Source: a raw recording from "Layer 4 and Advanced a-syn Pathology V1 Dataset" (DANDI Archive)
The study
Alpha-synuclein preformed fibrils, which seed Lewy-like aggregates, were injected into mouse primary visual cortex (V1). Neuronal calcium was then imaged in vivo, in layer 4 at 3-6 months after injection and in other mice at a later stage of pathology.

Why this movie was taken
It is one of many runs in the collection, a spontaneous activity run in live Scnn1a-Cre:GCaMP8s mouse 1087, 4 months after injection. The file does not say whether this mouse got fibrils or was a control. GCaMP8s, mainly in layer 4 excitatory neurons, brightens when they fire; it does not label aggregates. Left: two-photon fluorescence, fixed contrast. Right: same field, dF/F above each pixel's 30th percentile in the clip, black 0% to white +103%; fine speckle is noise and embossed edges are tissue motion. The clip is an excerpt (raw frames 654-1253 of 3000, imaged at 10 Hz), 4 averaged per frame, so 0.4 s per frame, 0 to 59.6 s. Frames were rigidly aligned, resized and smoothed; bleaching was not corrected. Scale is not recorded; the view may be rotated or mirrored.

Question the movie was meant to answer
What spontaneous calcium activity, if any, do the labelled V1 neurons show over this minute, and how is it distributed across cells and time?

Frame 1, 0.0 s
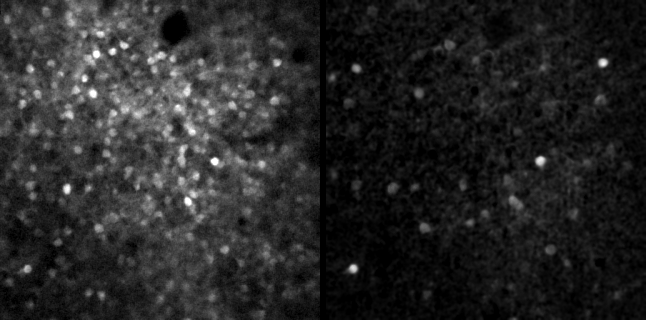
Layer 4 excitatory neurons in primary visual cortex fill this field. They receive visual input from the thalamus, excite one another locally and pass signals on, mainly to layer 2/3, while inhibitory neurons, unlabelled here, keep their firing sparse. When a neuron fires, calcium enters through voltage-gated channels and binds GCaMP8s, so the soma brightens within a fraction of a second and then fades as calcium is pumped out. The packed small somata sit in a haze of labelled dendrites and axons, and the large dark gap among them is probably a blood vessel, which carries no indicator.

The run asks how these cells fire without a deliberate stimulus. Alpha-synuclein aggregates could alter synapses and excitability, but this mouse's treatment is unknown and aggregates are invisible here, so the movie cannot assign a cause.

At the start, activity is sparse and scattered. Three well-separated somata show strong dF/F, and roughly a dozen more are weakly raised, perhaps from fewer spikes or from calcium still clearing after earlier firing. The neuropil is nearly quiet, arguing against a population-wide event now. Several brightly labelled somata show little dF/F, so their brightness probably reflects high indicator expression or steadily raised calcium rather than a fresh transient.

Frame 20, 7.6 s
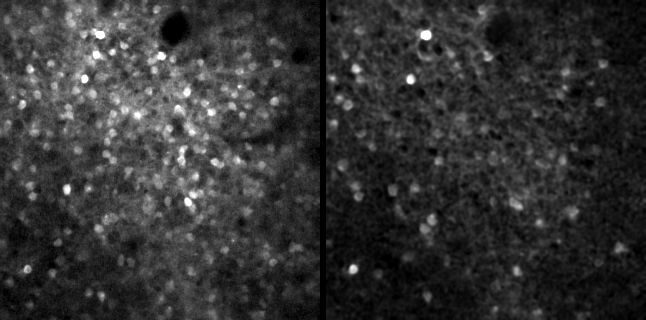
Layer 4 firing passes from one small set of neurons to another, then activity broadens. The central and upper-right neurons that were strongest at the start fall to roughly half by 1.2 s; the central one rebounds before both fade by about 3 s. Meanwhile two on the lower left brighten and stay raised until about 5.2 s. GCaMP8s normally decays well within a second after brief firing, so this persistence probably means repeated spikes or bursts. One upper-left neuron, already active, peaks near 5.2 s.

Most somata are dim at 6.4 s. By 7.6 s two other upper-left neurons are strongly active, many more are weakly raised, and the neuropil has brightened broadly, by about 20% in the upper left but only 8% in the lower left. Neuropil pools calcium from many dendrites and axons, so this uneven rise probably includes a modest shared input, perhaps thalamic drive or an arousal change; behaviour is not shown. The haze between somata also fluctuates on its own, dropping about 16% for one frame at 2.8 s, which makes any single broad swing uncertain. Embossed edges at 5.2 and 6.4 s indicate tissue motion, so some weak soma changes could be displacement.

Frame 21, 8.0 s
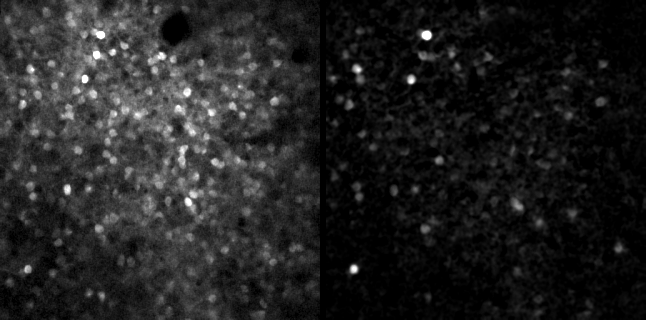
The broad rise in activity collapses within 0.4 s, leaving a sparse set of neurons still firing or clearing calcium. The neuropil falls across the field to near its quiet level, and many weakly raised somata dim with it. By contrast, the two strong upper-left neurons and one on the lower left stay bright, and a third neuron near the left edge keeps its strong signal or gains slightly.

This separation suggests that any shared input was brief and drove most cells weakly, while a few neurons probably fired more spikes, or fired later, so their calcium outlasts the pooled signal. Local excitation could prolong their firing, but the movie cannot show those connections. So fast a fall is compatible with GCaMP8s decay, though a short focus shift may have added to the 7.6 s rise, where a crescent edge appears beside one soma. The shared-input reading therefore deserves less confidence than the persistent soma signals.

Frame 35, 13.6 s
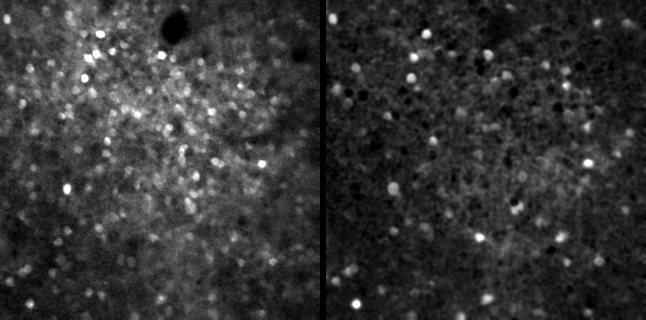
Layer 4 firing keeps changing hands, but part of the apparent turnover by 13.6 s is probably the tissue moving through focus. At 10.0 s a moderate, scattered group of neurons brightens with the central neuropil, which rises most near the lower centre, then most fade by 10.8 s, consistent with another brief shared input. The upper-left neurons and one on the lower left rise and fall repeatedly until about 11.6 s, which suggests recurrent bursts. A second lower-left neuron, near the corner, switches on from 10.8 s and stays near its maximum from 12.0 s, probably through sustained spiking.

From 12.8 s, neurons in the upper-left corner and right of centre become strong, and by 13.6 s many somata and the neuropil are raised. Yet the tissue pattern shifts at 10.8 s and again from 12.0 s: about 35 of 220 somata lose at least a quarter of their contrast while a similar number gain, leaving soma-sized dark holes, some paired with a bright crescent. Simultaneous loss and gain of cells fits a depth or uncorrected shift better than inhibition, which would not pair holes with crescents. Some newly bright neurons may therefore be firing and others merely entering focus, so this broad rise is weak evidence for a population event.

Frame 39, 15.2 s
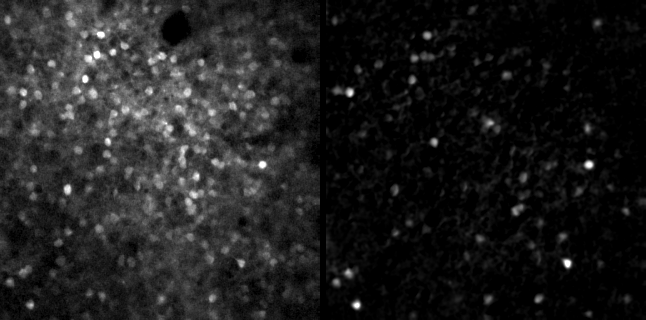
Layer 4 returns to sparse firing as the tissue settles back into its earlier focus. The soma-sized holes persist through 14.4 s, shrink amid embossed edges at 14.8 s and are gone by 15.2 s, which strengthens the motion explanation over inhibition. The neuropil falls mostly in those last two frames, so a fading shared input and returning focus cannot be separated.

A few neurons stand out. The one right of centre and one at the lower left stay strong across the shift, probably through repeated spiking. A lower-right neuron brightens by 14.4 s, before the holes clear, and stays strong afterwards, so it probably fired. Near the left edge, a soma that had been a hole is strongly active from 14.8 s, while its neighbouring hole merely returns to near baseline; refocusing alone explains the neighbour but not this excess. The lower-central neuron fades steadily, consistent with calcium clearance or leaving focus.

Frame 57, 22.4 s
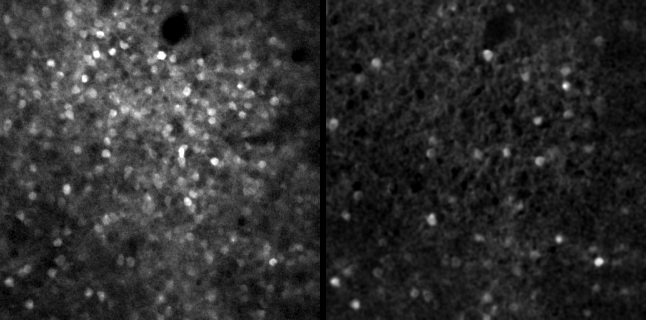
Layer 4 firing moves through successive small groups of neurons, then a broader rise appears at 22.4 s. The neurons near the left edge and right of centre fade over several seconds, while one at the upper right becomes strong by 16.0 s and wanes by 20.0 s. At the lower right, one active neuron dims as a neighbour brightens by 17.6 s and remains raised, probably through repeated spiking; the lower-left corner neuron also stays raised throughout, though weaker by the end.

At 18.8 s most somata are quiet. A different scattered set emerges by 20.0 s: a neuron right of centre peaks at 20.8 s and one at the upper left at 21.2 s. One beside the large vessel holds a moderate level from 19.2 s, dips at 22.0 s and is strongest at 22.4 s.

The final rise lifts the haze between somata by 7 to 15% across the whole field, straight after a dip at 22.0 s. Steadily bright somata keep their contrast, so the dark holes are cells left unchanged amid brighter surroundings rather than cells lost from focus. Shared input to the neuropil is possible, but so even and abrupt a swing could also come from out-of-focus light.

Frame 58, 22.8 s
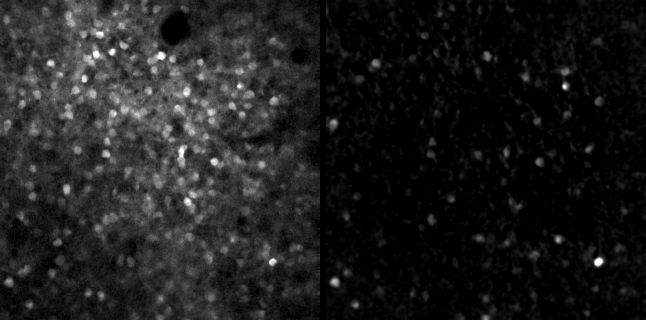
The broad rise in layer 4 lasts a single frame, while a small set of neurons remains active after it. The neuropil falls to near baseline across the field within 0.4 s, and the neuron beside the large vessel dims along with several around the centre and right of centre. Calcium being cleared after a brief, weak shared drive could do this, and the speed fits GCaMP8s decay. However, the field was also low just before the rise, so the swing is as fast up as down and need not be a discrete cortical event.

The lower-right neuron does the opposite, brightening in raw fluorescence and dF/F as its surroundings fall. Fresh spikes in that cell are the likeliest cause. An upper-right neuron and the lower-left corner neuron also stay strong, so their calcium outlasts the pooled signal.

Faint streaks and distorted soma outlines suggest slight tissue displacement, but the labelled somata keep their contrast, so a large focus change is unlikely.

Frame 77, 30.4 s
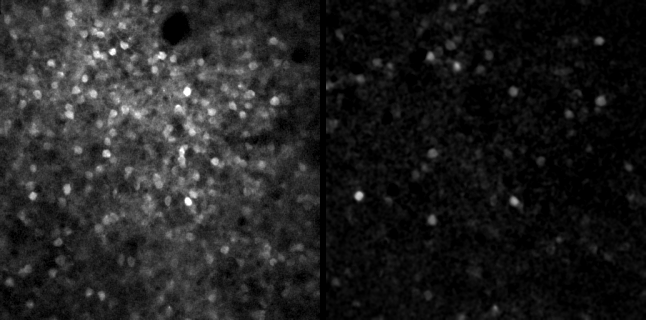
Layer 4 keeps firing one small group of neurons at a time while the neuropil rises and falls repeatedly. At 24.0 s the neuropil brightens across the field as the neuron right of centre becomes strong. That neuron stays near its maximum until 24.8 s, through the neuropil's decline, and is weak by 26.4 s, so it probably fired a burst that outlasted any shared input. Broad rises return at 25.6 s and, more weakly, at 27.2 to 27.6 s.

Between them, at 26.4 s, the haze between somata falls about 14% below its usual level and only scattered somata remain visible. Soma contrast and outlines are well preserved, so this is not simply a dimmer or defocused image; a lull in pooled neuropil activity or less out-of-focus light would fit. The lower-central neuron jumps to strong at 27.2 s and then fades over several seconds, while the left-hand neuron peaks near 29.2 s. The lower-right and lower-left corner neurons fade, so the active set has turned over.

Black marks any soma at or below its baseline, so the soma-sized holes amid raised neuropil at 24.0 s show cells that stayed quiet, not cells that moved.

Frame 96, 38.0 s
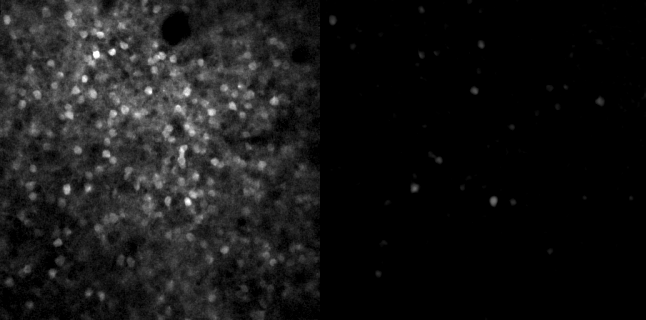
Layer 4 continues its relay of firing among small groups, mostly with staggered rather than synchronous timing. The left-hand neuron fades after 31.6 s as one at the upper right becomes strong by 32.4 s. By 34.4 s, a neuron beside the large vessel and two touching somata left of centre are strong. One of that pair dims by 35.6 s while its partner stays bright, so their spike trains probably differ. The lower-central neuron fades as its neighbour rises and persists, while another central neuron peaks at 36.8 s. A left-hand neuron flashes at 37.6 s with a faint process leaving its soma and is dim again 0.4 s later, as expected of a brief burst; neurons that stay bright for seconds are therefore probably spiking repeatedly.

The neuropil rises broadly at 31.2 to 32.0 s and 34.0 s, about 10% above its usual level, and drops about 13% below it at 35.6 s and again at 38.0 s, recovering between. In the dips the somata keep nearly all their contrast and sharp outlines, which a general dimming or defocus would not allow. The loss lies in the haze between cells, from quieter neuropil or less out-of-focus light; the movie cannot tell which.

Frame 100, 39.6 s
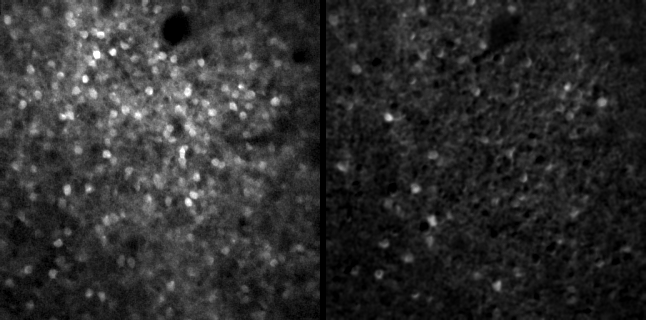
Layer 4's neuropil brightens broadly here, with a slight tissue displacement. From 39.2 s many somata gain crescents on the same side, but the remaining displacement is under half a pixel, a small fraction of a soma, and few labelled somata lose contrast. Small movements of the mouse or of the tissue itself could cause this; behaviour is not shown. The neuropil, mostly at or below baseline through 38.8 s, rises almost evenly across the field over those two frames. In other work, running raises the activity of layer 2/3 and layer 4 excitatory cells mainly during visual stimulation and little in darkness (PMC5030095), so an arousal contribution is possible but cannot be assumed.

The neuron toward the right edge stays raised throughout. Of the touching pair left of centre, the one that outlasted its partner earlier is again fainter, and by 39.6 s the two are nearly matched, with the partner slightly ahead; so small a difference amid displacement is weak evidence for separate firing. The newly bright somata at the left and lower left are compact. The dark soma beside the lower-left one is probably a neighbour at its baseline, so it does not by itself indicate displacement.

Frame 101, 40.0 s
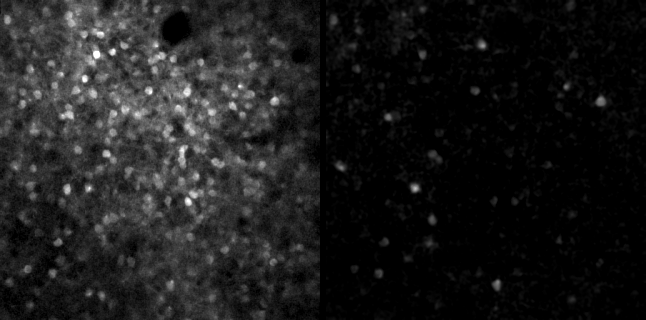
The broad neuropil signal drains away within 0.4 s, leaving a sparse set of layer 4 neurons that were active through it. The crescents fade in the same interval. That shared timing lets displacement explain some of the rise, but the shift was too small to account easily for a field-wide change of about 10%; rapid calcium clearance after a brief input, or a change in out-of-focus light, could also contribute. Most neuropil is now at or below baseline, which need not mean that its processes are silent.

The neuron toward the right edge and one at the lower centre stay visible. A left-of-centre neuron and one beside the large vessel brighten slightly as their surroundings fall, as compact, soma-shaped signals, so both probably fired fresh spikes. The lower-left neuron that had just lit up dims to about half but remains visible, as expected if a brief burst has ended and its calcium is being cleared.

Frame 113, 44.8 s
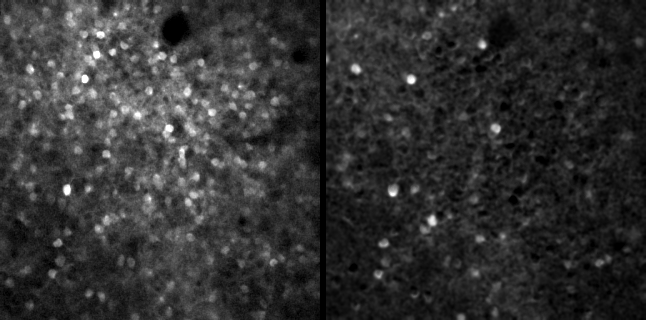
Layer 4 hands its firing to a new scattered set of neurons, most of which switch on by 44.0 to 44.8 s. At 40.4 to 40.8 s the haze between somata falls up to 17% below its usual level, evenly across the field, while soma contrast falls far less and outlines stay sharp; quieter neuropil or less out-of-focus light fits better than a simple dimming or defocus. The neuron beside the large vessel stays visible throughout, which suggests repeated spiking.

At 42.4 s a star-shaped set of branches appears at the upper left for a single frame. Its rise is abrupt and its contrast then declines over the next two frames without an accompanying jump in tissue position. This favours a brief calcium influx into dendrites, probably of a neuron whose soma lies out of the plane, over branches moving into focus.

By 44.0 s a left-hand neuron is very bright in raw fluorescence while its neighbour, active at 40.0 s, is dim. Upper-left and central neurons brighten too, and by 44.8 s another upper-left neuron and one left of centre join. Their compact, filled somata favour real spiking. The accompanying neuropil rise is larger on the left (up to 18%) than the right (about 10%), which supports some shared local input, although rimmed somata show that displacement contributes.

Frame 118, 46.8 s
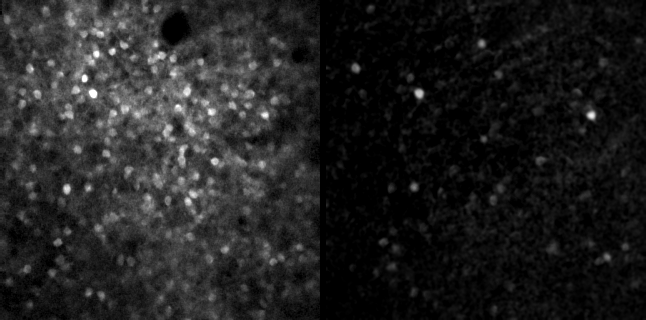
Layer 4 drops most of the set active at 44.8 s and hands firing to a few new neurons. Tissue motion peaks at 45.2 s, with embossed edges through the centre, and the neuropil falls sharply by 45.6 s as those edges subside, so displacement probably inflated the preceding broad rise. The left-hand, central and left-of-centre neurons fade more gradually, mostly by 46.0 to 46.4 s, as expected if their spiking stops and calcium is cleared. The left-hand neuron's neighbour fades less and ends the brighter of the two in dF/F, so their firing probably differs.

A neuron toward the right edge becomes strong by 45.6 s and stays so, while an upper-central one peaks then and wanes. At 46.4 s another upper-left neuron switches on, with faint processes leaving its soma. These are probably proximal dendrites filling with calcium as spikes propagate back into them; with edges now weak and the neuropil near baseline, fresh firing is likelier than refocusing.

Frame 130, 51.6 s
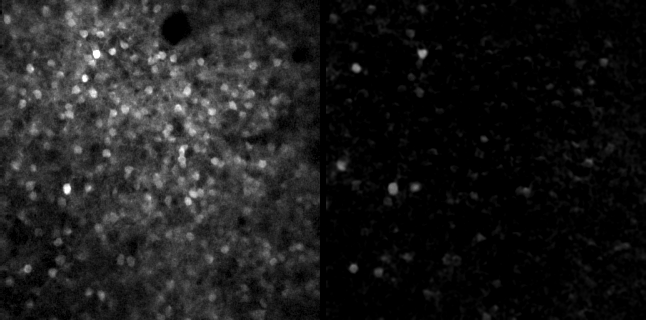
Layer 4 keeps relaying activity among a few neurons, now mostly on the left side, and several stay active for seconds. A lower-left neuron jumps to strong at 47.2 s and declines over the next two seconds. The far upper-left neuron strengthens by 48.4 s, holds through about 50.4 s apart from a dip with the whole field at 49.6 s, and is weaker by 51.6 s, while the one with processes brightens again at 48.4 s and then fades steadily. Such persistence probably reflects repeated spiking, since GCaMP8s clears faster than this. The neuron toward the right edge falls to about half by 48.4 s and has dropped out by 50.0 s.

The left-edge neuron is strong at 49.2 to 50.0 s. The left-hand neuron switches on again by 49.2 s and stays raised, overtaking the neighbour that outlasted it at 46.8 s, which supports separate spike trains. Another upper-left neuron and the lower-left corner neuron brighten by 51.6 s, when neuropil is low, favouring spiking.

The neuropil rises broadly at 47.2 s, about 10%, and less at 48.0 to 48.4 s, then falls about 15% below its usual level at 49.6 s while soma contrast is nearly preserved. Embossed edges accompany the smaller rise, so tissue motion probably contributes alongside any shared input.

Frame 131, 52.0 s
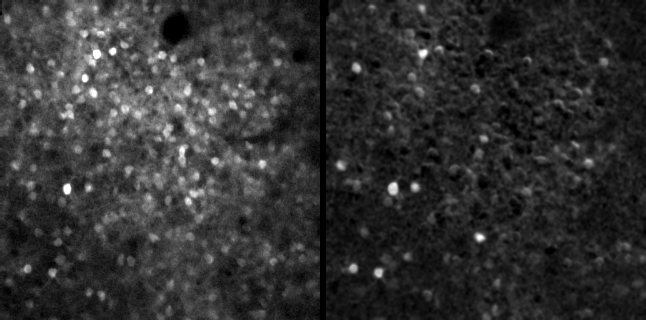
A lower-central neuron in layer 4 probably fires a fresh burst here, while tissue motion accompanies a broad signal rise. Its soma goes from faint to among the strongest in dF/F within 0.4 s, compact and filled, in a region with few embossed edges. A lower-left neuron also strengthens sharply, overtaking the corner neuron beside it, which itself about doubles. The left-hand neuron, its neighbour and the triangular upper-left soma brighten too, but part of their gain may come from the field-wide lift.

The neuropil rises almost evenly, by 9 to 16% across the field, so weak shared input is possible but no region stands out as its target. Many somata through the upper centre and right now carry a crescent on the same side with a dark patch opposite, the mark of displaced cells. One upper-left soma brightens in raw fluorescence, yet its dF/F is mostly a crescent, so movement or refocusing explains it better than spikes.

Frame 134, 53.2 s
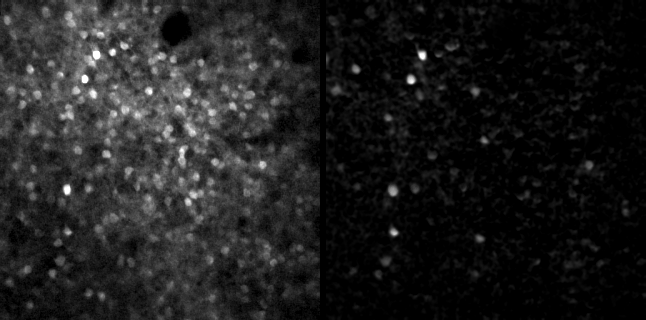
Layer 4 returns to sparse firing as the broad signal drains away, while two further neurons switch on. One upper-left neuron, only weakly raised at 52.0 and 52.4 s, is compact and strong by 52.8 s and holds; a lower-left neuron, above the pair active at 52.0 s, appears at 52.8 s and persists. Both rise as the neuropil falls, so fresh spikes are likelier than a field-wide lift.

A central neuron near the large vessel peaks at 52.4 s and then fades. The lower-central neuron declines stepwise over 1.2 s, which suits a burst ending and calcium being cleared and supports the earlier firing reading. The lower-left neuron beside the corner cell stays strong through 52.4 s before dropping, and the triangular upper-left neuron remains strong, probably through repeated spiking.

Most crescents vanish by 52.4 s, but the neuropil keeps falling until 53.2 s. Displacement alone therefore may not explain the rise; fading shared input or a slower focus or brightness drift could contribute.

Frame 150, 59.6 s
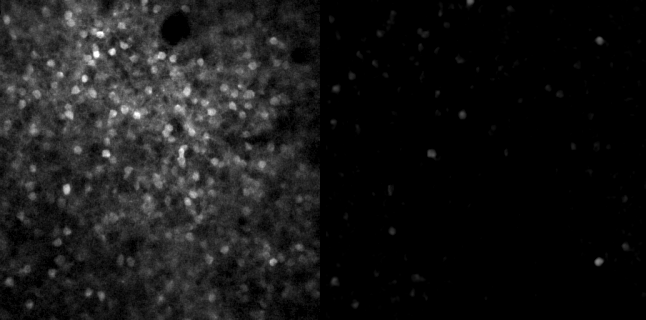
Layer 4 ends the clip as it ran throughout, with a few neurons firing in staggered turns. The two strong upper-left neurons decline over several seconds, while the upper-left corner neuron is strong by 55.2 s and has faded by 57.6 s. The lower-left neuron weakens, then brightens again from 56.0 s to a peak at 56.4 s, probably with a second burst. A neuron left of centre becomes strong by 57.6 s, also in raw fluorescence, and the lower-right neuron by 58.4 s. Both outlast the neuropil's fall, as does another left-of-centre soma, so fresh spikes are likely.

The modest neuropil rise at 57.6 s is full of embossed edges, and somata lose and gain contrast around it, so tissue motion probably contributes alongside any shared input. At 54.4, 55.6 and 59.6 s the haze between somata drops across nearly the whole field, most deeply at 55.6 s, by about 18%. The somata keep most of their contrast, so quieter neuropil or less out-of-focus light is likelier than a simple dimming or defocus; the few somata still visible show that firing had not stopped.

Across this minute, sparse, asynchronous somatic firing is therefore well supported, but population-wide events are not. Without a known treatment or a comparison mouse, this pattern cannot be linked to alpha-synuclein.

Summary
Layer 4 excitatory neurons relay thalamic input within primary visual cortex, while inhibition keeps their firing sparse. Spikes admit calcium, which GCaMP8s reports as soma brightening that fades as calcium is cleared.

Scattered neurons were active from 0.0 s, and the active set kept changing: by 15.2 s strong cells were right of centre, at the left edge and at the lower right; by 46.8 s, at the upper left and toward the right edge. Some neurons returned, including an upper-left cell active in the first 12 s and again from 44.8 s. Some signals lasted one frame, as at 37.6 s, but many lasted seconds, probably through repeated spiking.

The haze between somata rose about 10 to 15% at 7.6, 10.0, 13.6–14.4, 22.4, 24.0, 25.6, 32.0, 34.0, 39.6, 44.8–45.2, 47.2 and 52.0 s, and fell 13 to 18% at 2.8, 26.4, 35.6, 38.0, 40.4–40.8, 42.8, 49.6 and 55.6 s. Somata kept most of their contrast in the falls, so neither simple dimming nor defocus explains them; quieter neuropil or less out-of-focus light could. Around 12.0–14.4 s a sustained tissue shift removed some cells from focus and brought others in.

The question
The movie answers partly. Labelled neurons do show spontaneous calcium activity: compact somata brighten one or a few at a time, spread across the field without an obvious fixed cluster, and mostly with staggered timing. The frames at 0.0, 15.2 and 46.8 s show different active sets over low neuropil, and 52.8–53.2 s shows neurons switching on as neuropil falls.

Population-wide events remain unproven. The rises at 7.6, 10.0 and 44.8 s differ between parts of the field, which favours some real shared input, but most are nearly uniform and reverse within a frame or two. Equally large, rapid swings occur in two other runs of this mouse, including one with visual stimulation, whereas two other mice show slower swings about half as large, so the source is probably specific to this animal or session. Event rates and correlations need cell-by-cell traces. Steady firing may also be hidden by the percentile baseline. No effect of alpha-synuclein can be inferred.

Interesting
1. Neighbouring neurons differ in timing. The touching pair left of centre separates at 35.6 s, and the left-hand pair trades dominance between 44.0 and 49.2 s. They may receive different inputs despite their proximity. Moderate confidence, since motion can mix adjacent signals. Test with motion-corrected, neuropil-subtracted traces and paired recordings.

2. About nine of the thirty brightest somata, several of them central, never rise more than about 30% in dF/F. This could mean high indicator expression, sustained calcium or cell stress. The pattern is clear; its cause is not. Test with a calcium-independent reference label, lifetime imaging, and later histology for aggregates and cell health.

3. Dendrite-like branches at the upper left light up for one frame at 42.4 s and then fade without a jump in tissue position. This could be a dendritic calcium event in a neuron whose soma lies out of plane. Low to moderate confidence, from a single event. Test with faster, volumetric imaging and a calcium-insensitive reference channel.

